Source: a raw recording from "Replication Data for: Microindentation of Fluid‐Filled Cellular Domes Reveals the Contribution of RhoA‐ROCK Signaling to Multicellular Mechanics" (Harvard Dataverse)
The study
The authors indent fluid-filled domes, places where a cultured cell monolayer lifts off the dish, with a micro-tensiometer to examine RhoA-ROCK signalling in multicellular mechanics. Cell type and species are not stated; iPSC-derived choroid-plexus-like epithelium is inferred from a lab sheet.

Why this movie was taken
It belongs to a permeability assay with 4 kDa dextran, in which nine fields were each recorded twice at '0hr' and twice at '2hr' of Rho activator (Rho Activator II, inferred; dose unknown), with no untreated time-matched control. This is field 2, the last of its four recordings, begun 183 min after the first baseline began, with higher detector gain and, in some fields, changed focus. Live top view, one confocal plane, 4x/0.2 NA, binned 2x2, 3.04 µm/pixel, field 3.1 mm wide; 15 frames 86 s apart, 0 to 1198 s. Grey is 488 nm-excited fluorescence, inferred to be dextran; darker areas then hold less dye in the optical section. No cell label is recorded, domes are not annotated, and bright specks are unidentified and clipped. Contrast is set per movie, so brightness cannot be compared between movies. Dextran and drug addition times are not recorded; no stimulus is recorded during filming.

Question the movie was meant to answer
Does the dextran distribution across the monolayer change over 20 min at nominal 2 h of Rho activator, and where?

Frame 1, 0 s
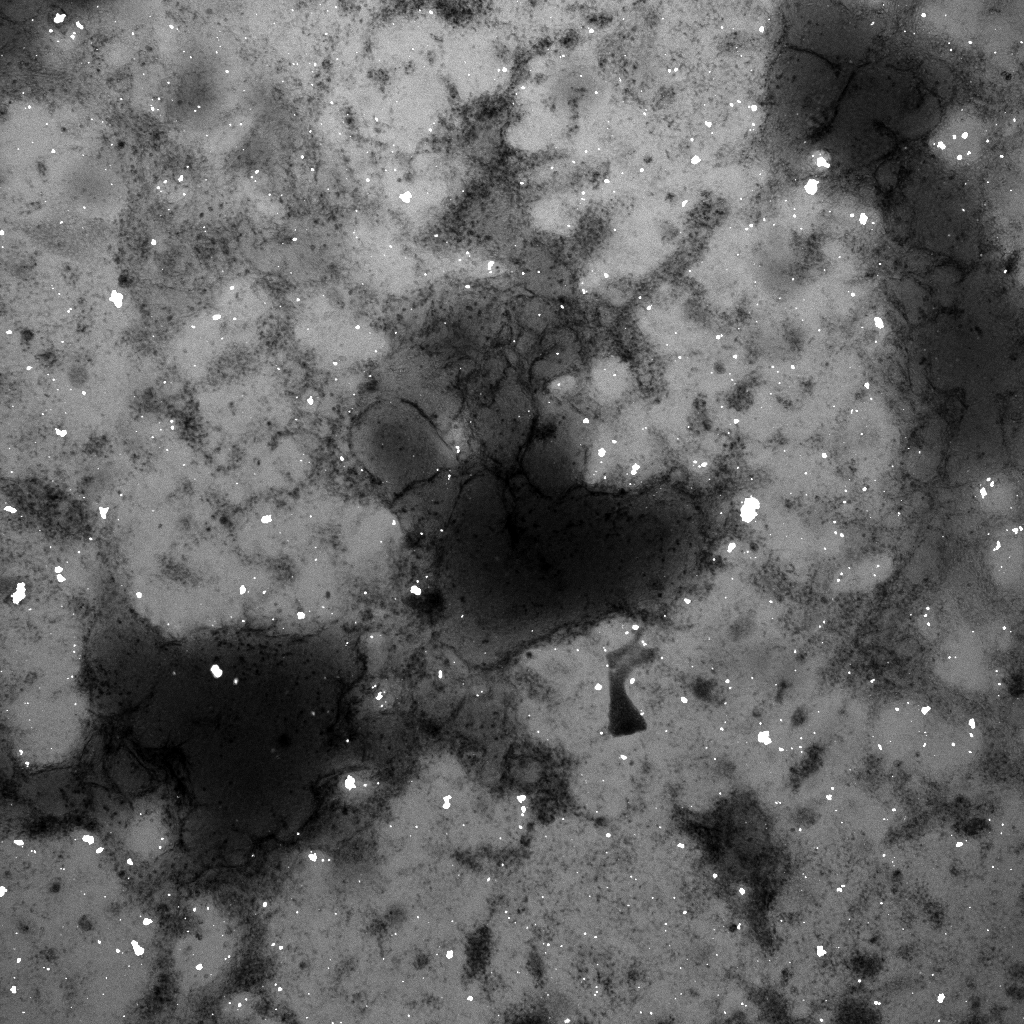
The system is probably a choroid-plexus-like epithelium, a monolayer whose tight junctions limit passage between cells. In dome-forming epithelia generally, ion pumping draws water beneath the sheet; the trapped fluid lifts it off the dish, and junctions plus cortical actomyosin hold the pressure. RhoA, through ROCK, activates myosin II. Too much contraction can stress junctions and make them leak, or tighten the sheet over the fluid. The 4 kDa dextran tests this, since it is small enough to pass through loosened junctions.

At nominal 2 h of activator, the dye is already strongly uneven. Broad, smooth dye-poor regions, the largest nearly a millimetre across, lie in the centre, at lower left and along the upper right. They are probably domes or raised sheet displacing dye, with dye-poor fluid beneath, though thick cell masses could look similar. Dark branching lines converge within and around them, perhaps folds or cell cords pulled by tension. Between them, dye-rich areas hold cell-scale dark stippling, probably cells or clusters excluding dye. A sharp-edged wedge below the central region is unidentified.

If these are domes facing dyed medium, their darkness suggests dextran has not equilibrated across their walls. One frame cannot show whether it is entering; filling over 20 min would suggest leakage.

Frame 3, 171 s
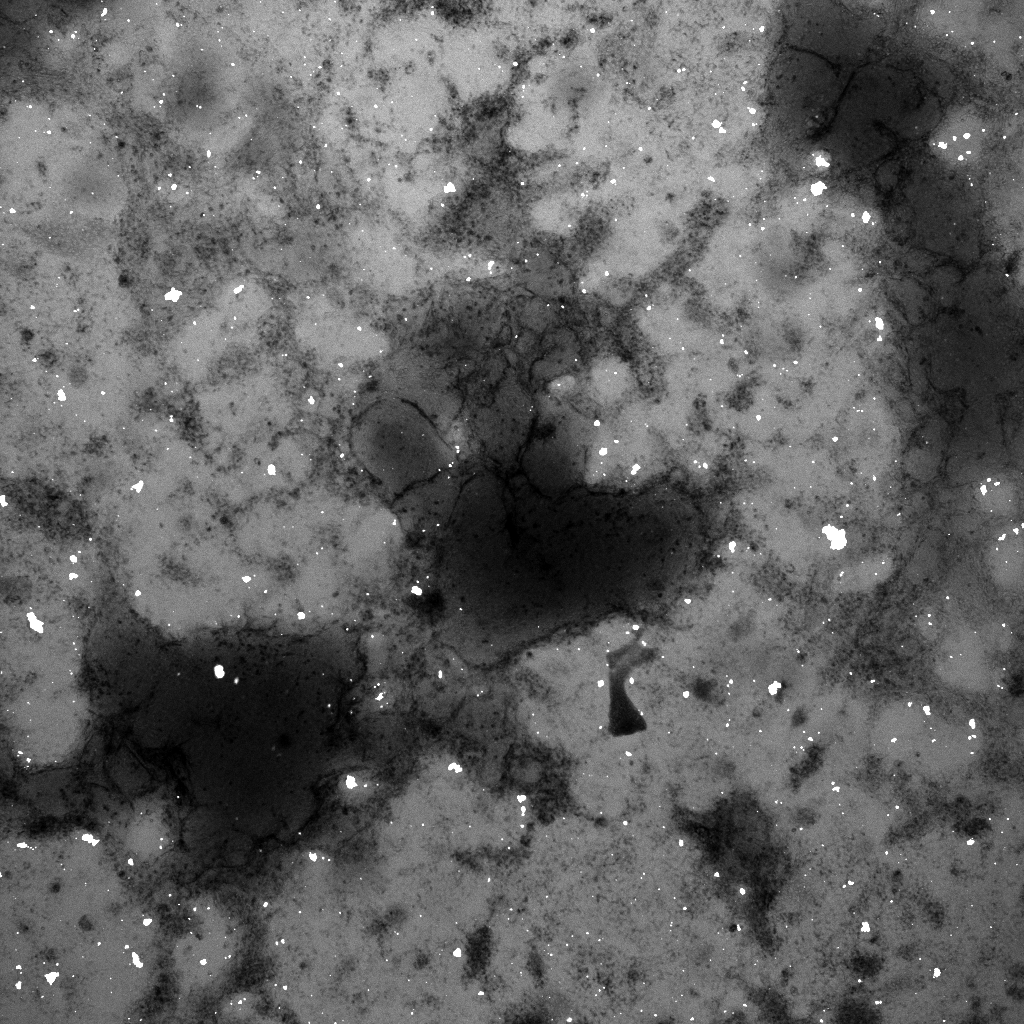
The sheet keeps its shape over these three minutes, and dye-poor regions show no clear filling. The folds and cords within the presumed domes stay put and their edges remain sharp, so there is no visible collapse or wave of contraction. This stability is informative: 4 kDa dextran typically diffuses freely about 200 µm in this time, which should blur the boundaries if dye-rich and dye-poor fluid met openly. An epithelial wall with restrictive junctions probably separates them, although solid cell masses excluding dye would look equally stable.

Some bright particles move across the dye-rich areas, while others stay fixed, including several beside or over the dark regions. The largest, near the central region, shifts about 70 µm, then roughly 300 µm in another direction, suggesting it is loose in unsteadily moving fluid, perhaps convection, rather than a crawling cell. The fixed particles are probably stuck to the sheet or dish. Their movement does not measure dextran permeability.

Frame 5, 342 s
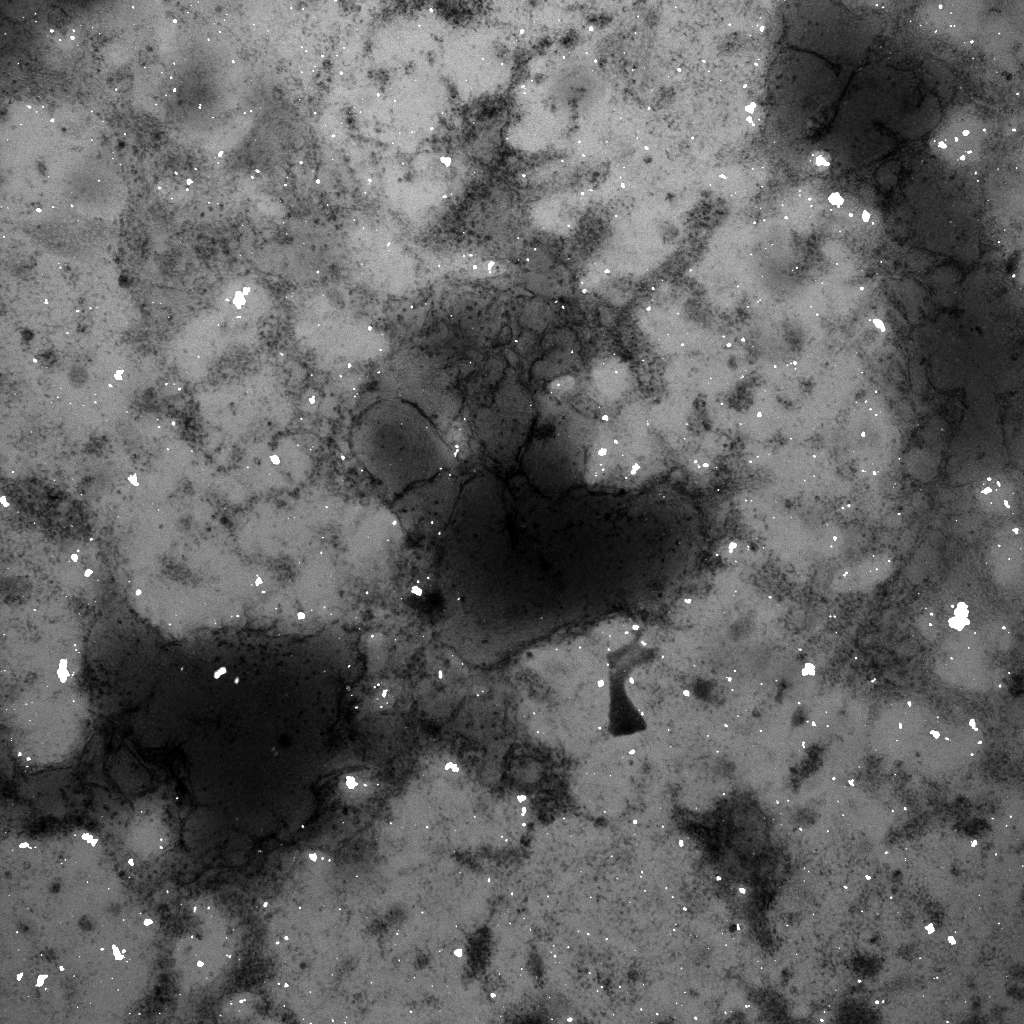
The epithelium still holds its dye-poor compartments nearly six minutes into filming, but dye may be starting to enter. Relative to the dye-rich areas, the darkest part of the lower-left presumed dome has brightened by about 4% since 171 s and the central lobe by about 3%. This is close to the limit of detection and too slight to see by eye. The folds and cords stay in place and the cell-scale stippling keeps its pattern, so there is no visible tearing, dome collapse or contraction of the sheet. Any RhoA-driven tension is probably near steady state, though a still sheet does not show how strongly myosin is pulling.

The fluid keeps moving: the largest particle travels about 230 µm, then turns and covers about 270 µm more. Others travel in different directions, which rules out simple stage drift. A particle over the lower-left presumed dome turns but hardly travels, so it is probably tethered to the sheet. If the dye-poor regions opened freely into this moving fluid, flow as well as diffusion should mix them. Their persistence therefore modestly strengthens the barrier interpretation, with at most a slow leak; solid cell masses remain possible.

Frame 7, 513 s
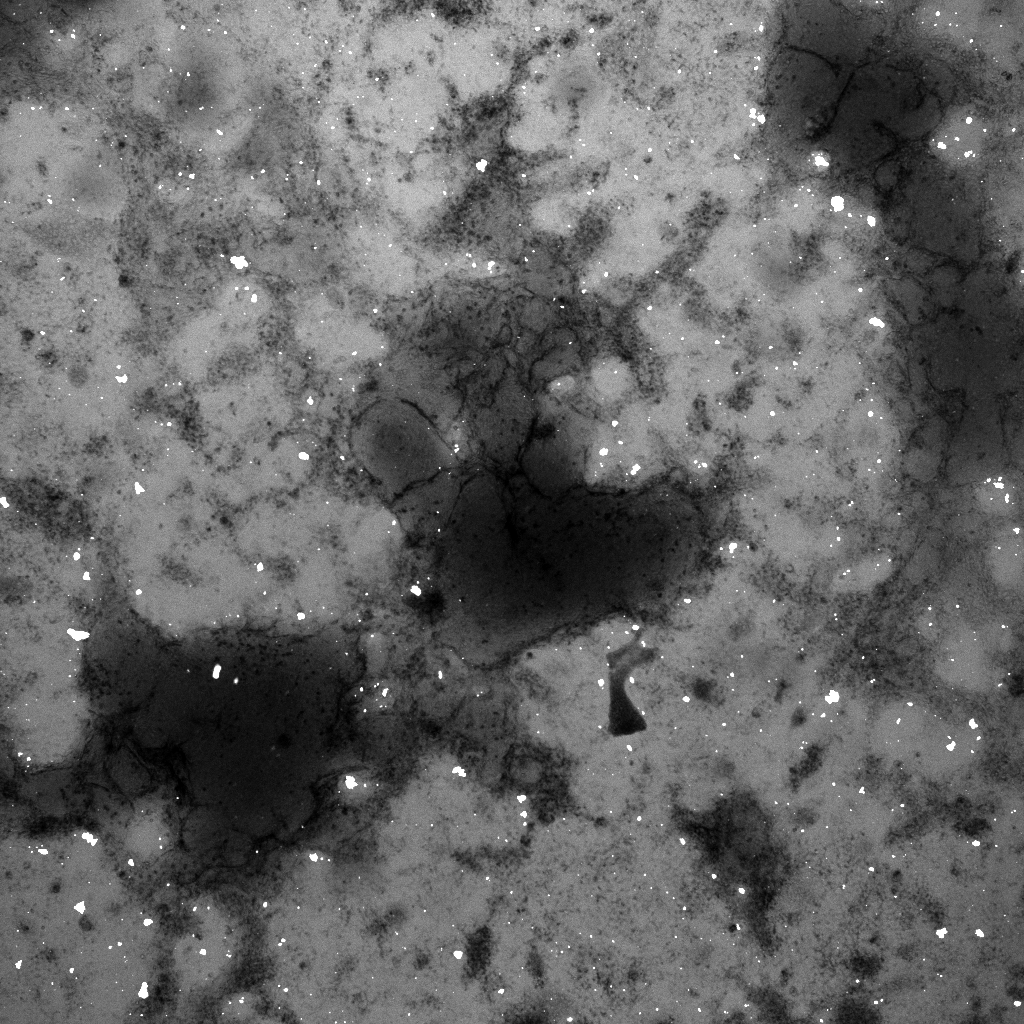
The presumed domes are slowly gaining dye signal while the sheet shows no tearing, collapse or contraction. Relative to the dye-rich areas, the darkest part of the lower-left region is now about 11% brighter than at the start, and that of the central lobe about 7%. An opaque-looking wedge and the folded area above the central lobe do not brighten with them, so this is not a general rise in background. A slow leak of 4 kDa dextran through junctions would fit; so would a slight settling of the sheet that lets dyed medium into the optical section. By now, freely diffusing dextran would typically have spread about 350 µm since filming began, enough to reach the middle of the central lobe from its edges, yet the lobe stays far darker than its surroundings. Open contact with dye-rich fluid is therefore unlikely.

The fluid moves independently of the sheet. The largest particle drifts about 220 µm and then is no longer in view, having probably left the field. Near the lower-left presumed dome, one loose particle moves toward it by about 250 µm while a neighbour moves away by about 140 µm, perhaps carried by flow at different heights. The particle over that dome again turns almost in place, supporting the idea that it is tethered.

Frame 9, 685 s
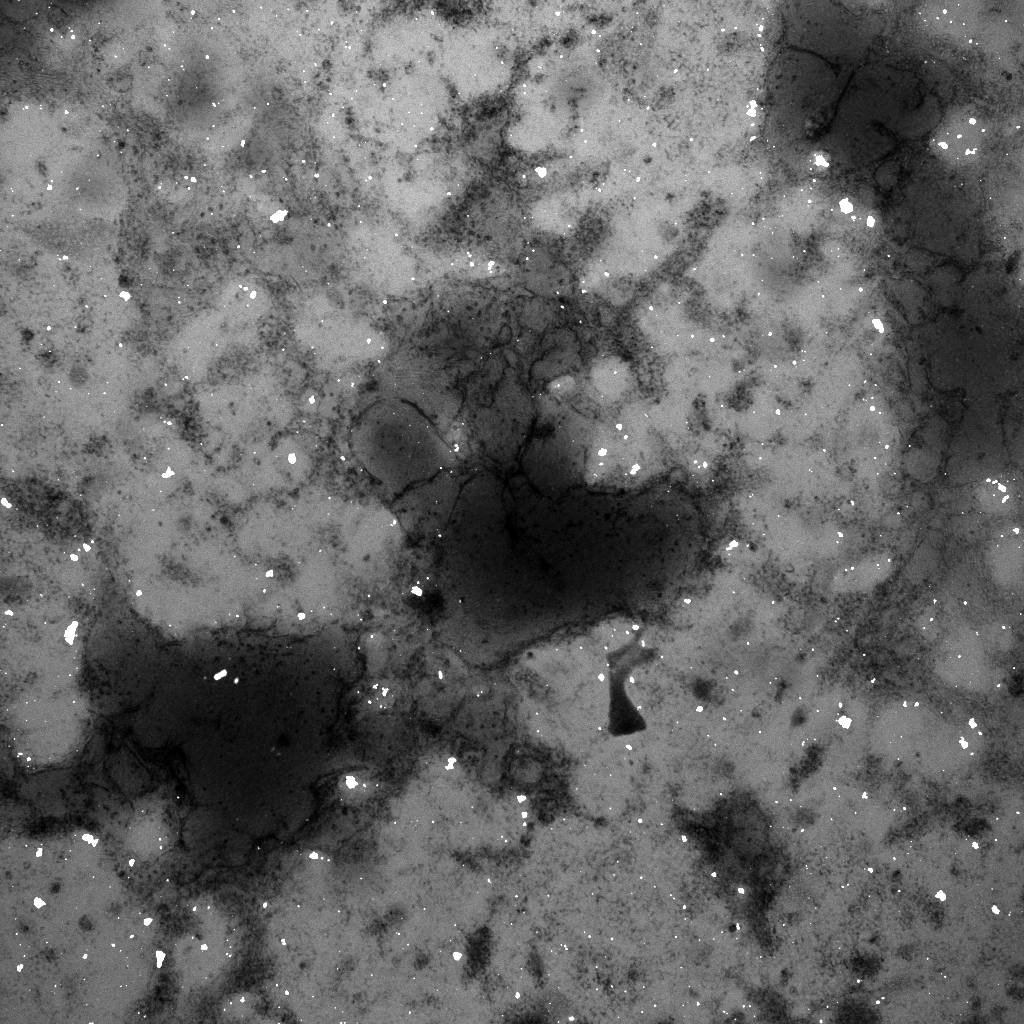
The epithelium keeps its compartments separate, but they are not at a steady state: the dye signal within them is still creeping up. The darkest part of the lower-left presumed dome is now about 15% brighter, relative to the dye-rich areas, than at the start, and that of the central lobe about 9%. The upper-right band has gained about 4%. The rise is spread through each region and no front advances from an edge, which suits entry at many places across a dome wall better than one open breach, although dye light from above or below the plane could also look even. The stippling keeps its pattern and the cords stay put, so there is no sign of tearing or new ROCK-driven contraction. Without an untreated control, this neither shows nor excludes an activator effect.

The fluid over the sheet keeps changing direction. In the upper left, one loose particle goes about 130 µm sideways, then about 100 µm at right angles; another covers about 100 µm, then about 160 µm. Such unsteady flow should keep refreshing dye outside the compartments, so poor dye supply is an unlikely reason for their darkness. Beside the lower-left presumed dome, a large particle that travelled farther in earlier minutes now mostly rotates, staying within about 50 µm, perhaps held in a local eddy.

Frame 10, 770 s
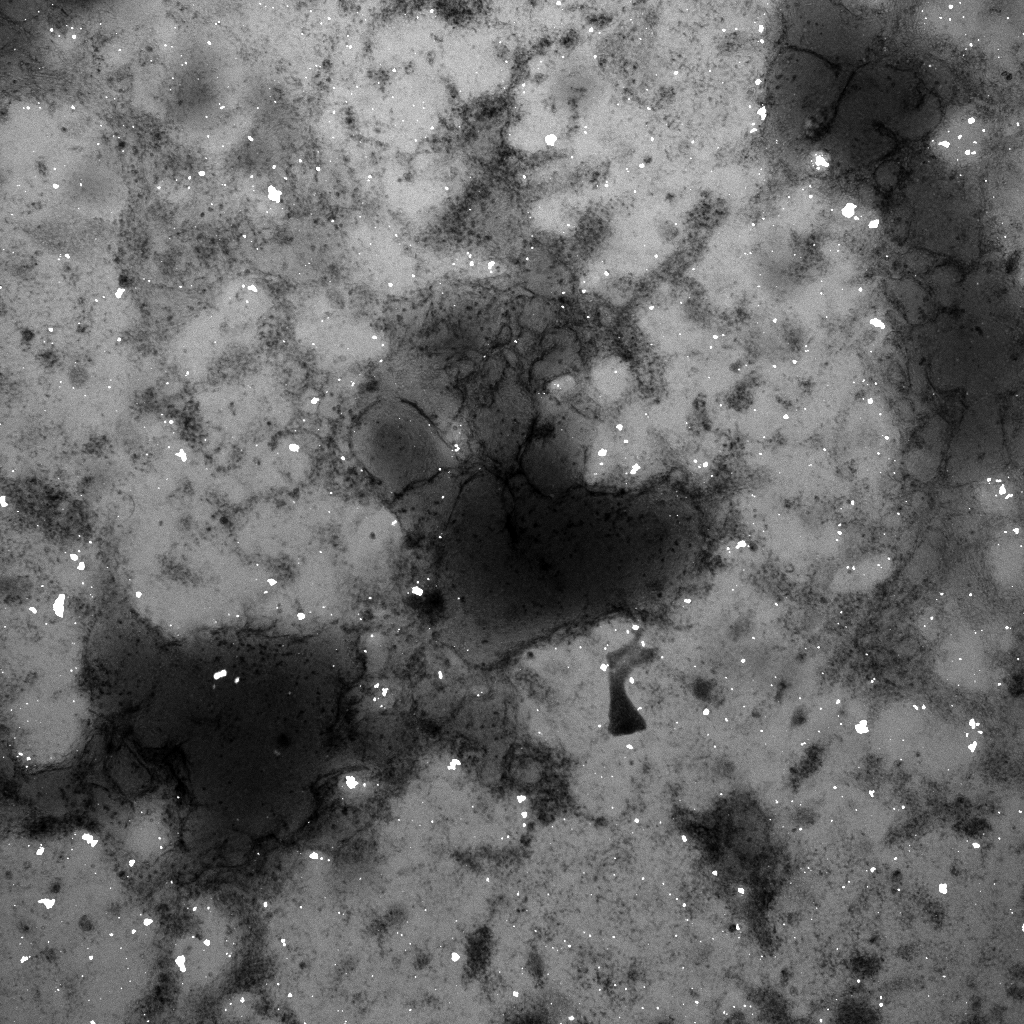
The epithelium continues to take on dye signal slowly within its dye-poor compartments. Over this 86 s the darkest parts of the lower-left presumed dome and the central lobe each gain another 2–3% relative to the dye-rich areas, bringing the rise since the start to about 18% and 12%. The cords and cell-scale stippling stay in place, so neither an abrupt junction failure nor fresh contraction is evident. Near 13 min the sheet looks mechanically steady while its contents brighten, as expected for a slow leak, though slight settling of a dome or more out-of-focus dye light could add to it.

The overlying fluid flows more coherently than before. Several loose particles in the upper left and near the top centre drift roughly the same way, by about 35 to 105 µm, while several in the lower part of the field move sideways by about 25 to 65 µm. That regional pattern fits slow circulation, perhaps thermal convection, better than independent crawling by cells. The large particle beside the lower-left presumed dome travels about 90 µm, so it is loose. The one over that dome barely moves, as expected if tethered.

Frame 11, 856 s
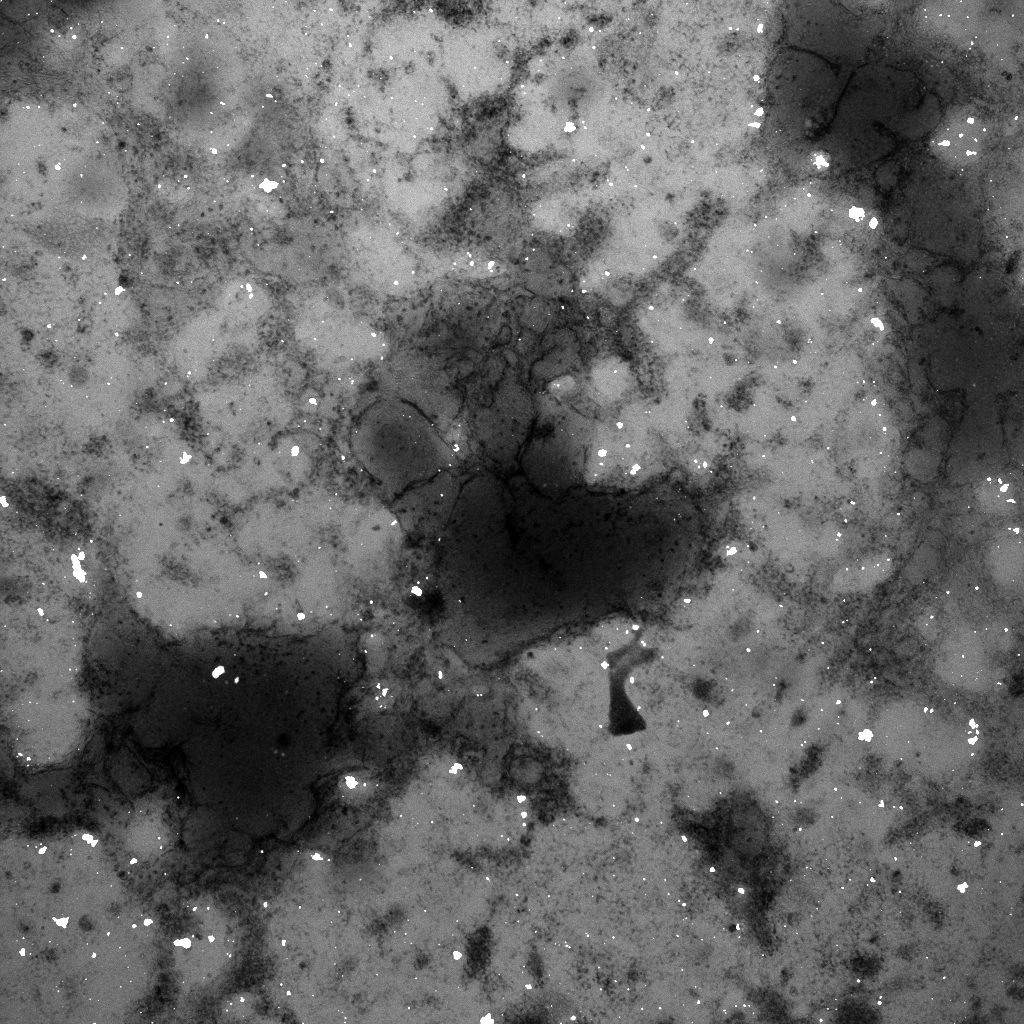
The epithelium holds its dye-poor compartments through another 86 s without a further measurable gain in dye. The darkest parts of the lower-left presumed dome and the central lobe stay about 18% and 12% brighter than at the start, so the slow rise pauses or is too small to resolve over one interval. The lower-left dome's scalloped edge and bordering folds are unchanged, so neither sudden junction opening nor tissue-scale contraction is visible. Beyond 14 min, this fits a restrictive wall with a slow leak.

The clearest change is in the fluid. The large loose particle beside the lower-left dome travels about 130 µm and now meets or overlaps two smaller particles that had stayed nearby. They may have stuck together, or may simply overlap in this view. Near the top centre one particle drifts about 70 µm, while two below the dome move about 60–75 µm in different directions, so the flow is less coherent than in the preceding interval. The particle over the dome again turns almost in place, with its small neighbour still beside it, probably because both are attached.

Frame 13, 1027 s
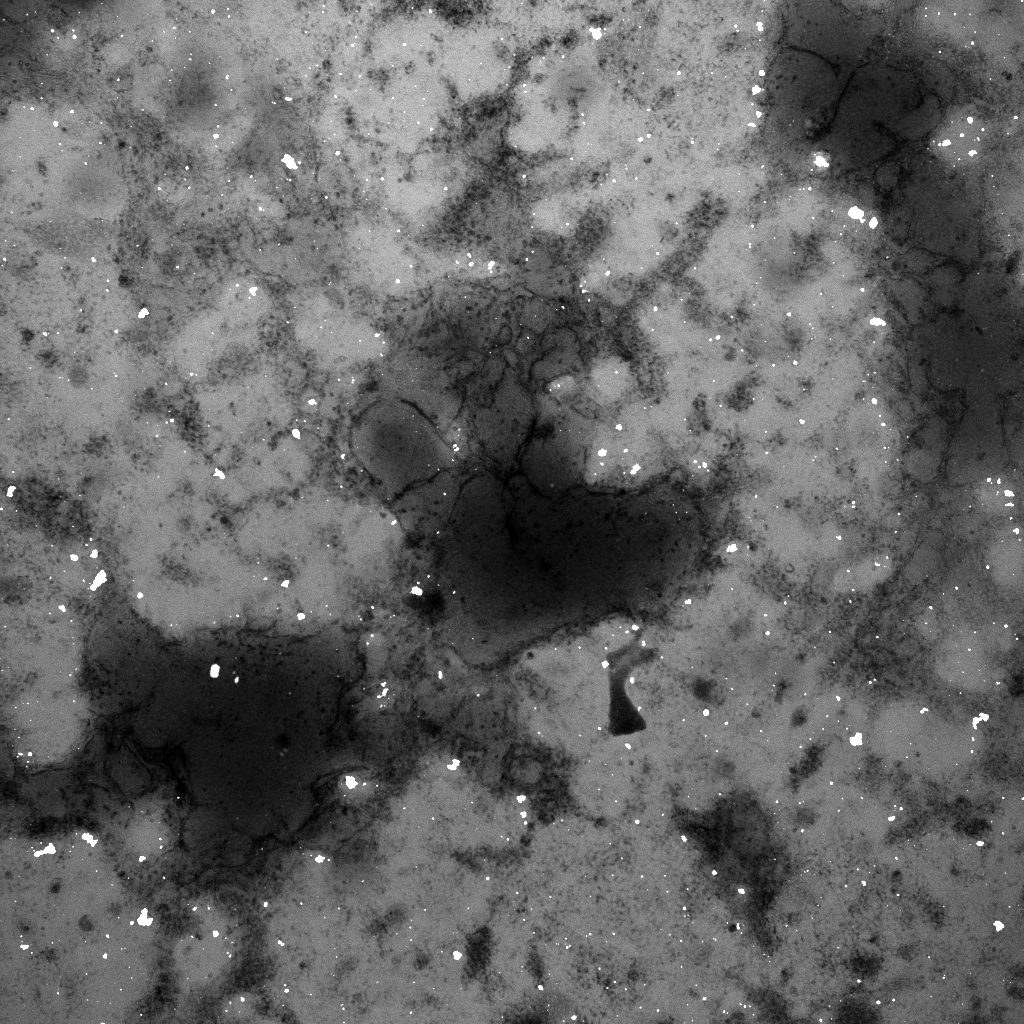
The epithelium's dye-poor compartments keep gaining dye signal slowly, about 17 min into filming. Relative to the dye-rich areas, the darkest part of the lower-left presumed dome is now about 21% brighter than at the start, that of the central lobe about 14%, and the upper-right band about 7%. Over this time free 4 kDa dextran would typically diffuse about 500 µm, comparable to the shorter dimension of the central lobe, yet the lobe's core still has less than a fifth of the brightness outside. That mismatch points to a restrictive but perhaps slightly leaky wall rather than open mixing. The folds and cell-scale stippling stay in place, so there is no visible sign of new RhoA-ROCK contraction or abrupt junction failure.

The fluid again moves while the sheet does not. The large particle beside the lower-left dome travels about 100 µm away from its two small neighbours, then partly back by about 60 µm. The neighbours barely move, so the three had not firmly stuck together; they probably just overlapped. The top-centre particle accelerates toward the field's edge, covering about 115 µm, then 185 µm. Others head differently, indicating uneven local circulation. The particle over the dome only turns, still consistent with tethering.

